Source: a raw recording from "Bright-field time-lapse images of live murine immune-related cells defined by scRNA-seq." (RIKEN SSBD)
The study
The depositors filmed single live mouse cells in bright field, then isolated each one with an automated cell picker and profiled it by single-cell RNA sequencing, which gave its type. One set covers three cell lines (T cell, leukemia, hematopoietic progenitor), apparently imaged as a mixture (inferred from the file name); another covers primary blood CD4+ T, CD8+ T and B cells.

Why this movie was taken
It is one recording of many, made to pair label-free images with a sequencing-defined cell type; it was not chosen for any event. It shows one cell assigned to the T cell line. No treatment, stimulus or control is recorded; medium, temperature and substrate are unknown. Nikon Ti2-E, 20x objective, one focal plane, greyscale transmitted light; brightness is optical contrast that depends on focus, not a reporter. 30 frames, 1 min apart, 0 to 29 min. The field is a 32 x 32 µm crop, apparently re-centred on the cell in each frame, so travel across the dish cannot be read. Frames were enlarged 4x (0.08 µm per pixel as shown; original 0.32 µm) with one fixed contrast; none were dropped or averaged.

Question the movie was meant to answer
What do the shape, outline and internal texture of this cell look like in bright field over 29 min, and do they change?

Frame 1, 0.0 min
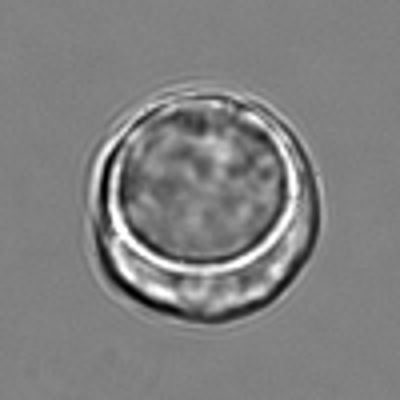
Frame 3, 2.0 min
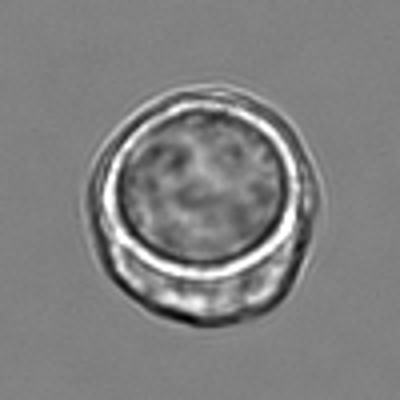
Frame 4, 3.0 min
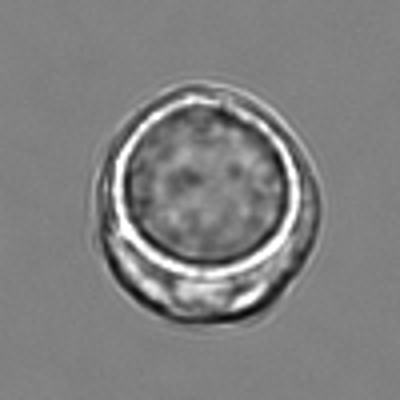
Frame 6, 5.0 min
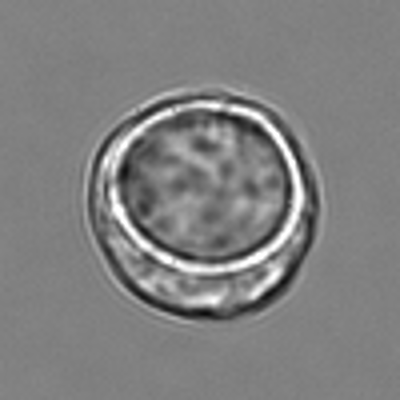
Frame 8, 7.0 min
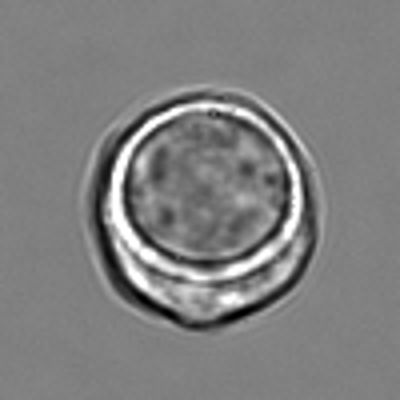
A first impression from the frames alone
A stable 13-14 µm compartment with contrast opposite to the cell outline: giant vacuole, or a second body at another depth. Seen: in every frame the compartment's boundary is as strong as the cell's own edge and reverses its bright and dark sides, and its size hardly changes. Per the notes, three other cells of this line lack it. Known: a boundary this strong is unusual for a nucleus, and a fluid vacuole would reverse contrast. Known too: bright-field contrast flips across focus, so a normal refractive body whose equator lies on the other side of the focal plane could look the same. Inference: a giant vacuole is favoured, but a cell-in-cell or stacked pair is a serious alternative, and it would make the single-cell RNA profile a doublet.

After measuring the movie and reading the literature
Large round body inside a T cell, unidentified
One of six mouse cells examined keeps a nearly round 13.5 µm body inside an outline about 18 µm wide for all 29 minutes; what it is was not tested, and a fluid-filled vacuole, an ordinary cell body on a wide base and a second cell all remain possible.

The tests that would settle this, a focus series, dyes and the transcriptome, could not be run. What follows is one cell of six and its identity is untested.

The cell looks like a signet ring: a round body fills most of it and the rest forms a crescent on one side. That is confirmed. The ring was found in 30 of 30 frames, 13.45 ± 0.21 µm across, without meaningful growth, and it moved about half as much as the ruffling cell edge (0.20 against 0.43 µm rms per minute). Its edge is bright outside and dark inside almost all the way round, and the lower cell edge has the opposite order. It is not a product of averaging, since each frame is one focal plane.

The first reader's framing needs a correction. In the five other cells, the normal outline is bright outside and dark inside. The ring therefore looks like an ordinary cell edge, and the outer margin is the odd one. Either focus lies above this cell's equator and the ring bounds something less dense, or focus is as usual and a dense body stands above a wide base. Simulation does not choose: vacuole r = 0.84, raised body 0.80, stacked cell 0.79; a plain nucleus did badly at 0.25.

Nor is the look unique. Another T cell, p4_66, formed a lobe and arc over frames 26-29, became a closed ring with crescent in frame 29, and was nearly plain again a minute later. None of the five others keeps it.

The interior leans weakly towards a vacuole. Its texture is on average the faintest of six cells (0.068 against 0.091-0.169), though single frames overlap and focus affects the ratio. Without realignment its pattern barely persists for a minute (0.02, against 0.17-0.27 in the other T cells), but a progenitor cell is nearly as low (0.05). With small shifts allowed, it persists as well as p4_66 (0.34 against 0.36). A dark spot also stays recognisable in frames 25-29. So a moving rind over clear fluid is possible, not shown.

I put a giant vacuole at about 40%, a raised ordinary body at 32%, a second cell at 22% and a nucleus at 5%. Neither the vacuole nor the doublet warning should be treated as established. The record says nothing about it and no source paper was found. The nearest paper opened, PMC11542918, shows single giant vacuoles in detached epithelial cells, mostly after actin disruption. If this is a vacuole, what is left as new is the T-line cell type with no recorded treatment.

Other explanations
1. Ordinary single cell, round nucleus-bearing body raised over a spread base, about 32%. For: polarity and width match normal outlines; r = 0.80 with focus below the body's equator, as in the other cells; p4_66 frame 29 shows an ordinary cell doing this. Against: lasts 30 of 30 frames here; outer edge as strong as a thick layer; interior texture faint.
2. Second cell, stacked or engulfed, about 22%. For: ring the size of a whole sibling cell with normal polarity; stack r = 0.79. Against: faint interior; ring stays within the outline, although the upper rim is not resolved; the concentric cell-in-cell simulation did not show the observed order at any focus, by eye and for one set of indices. Rotation of an inner cell is not excluded: lag-1 0.470 against 0.437 far, z 2.0.
3. Nucleus alone, about 5%. Weak edges in simulation and r = 0.25, few parameters tried.
4. Processing artefact, below 1%.

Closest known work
PMC11542918 (opened): nearest known. Suspended MCF-10A and other secretory epithelial cells form one giant unilocular vacuole filling most of the cell after actin disruption, occasionally without it. Same: one very large round body in a non-attached-looking cell. Differs: epithelial, mostly drug-induced, nature shown by dyes and electron microscopy; cell types from other tissues did not form it (I saw no list naming T cells). What would be left as new, if a vacuole: a T-line cell with no recorded treatment.
PMC7822940 (passages opened): entotic cell-in-cell followed with a pH reporter in epithelial cancer lines. Same: a body within a vacuole. Differs: cell type and fluorescent proof.
PMC7358670 (abstract only): vacuolated blood lymphocytes in CLN3 disease. Differs: patients with an inherited disease.
PMC7495748 (abstract only): signet-ring large B-cell lymphoma. Differs: human fixed tissue.
PMC4329815 (abstract only): review of vacuoles from disturbed macropinocytosis. Differs: induced, no T cells in the abstract.

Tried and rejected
A check crashed after one movie. A check's circle search jumps to wrong circles in some main-movie frames, so its main-movie area and texture values are not used.
A check's pattern comparison had faults: a square window that reached the ring in small cells, and selected frames that were not always one minute apart. Repeated with a circular window and strict pairs: the zero-shift difference from the three other T cells stands, but with shifts it largely goes, so my first statement that the interior is almost wholly refreshed each minute is withdrawn.
Rotation matching discriminates poorly, far-lag values 0.36-0.48. Simulations used guessed indices and apertures; 0.84 against 0.80 is not decisive. Searches on defocus and nuclear index gave nothing used.

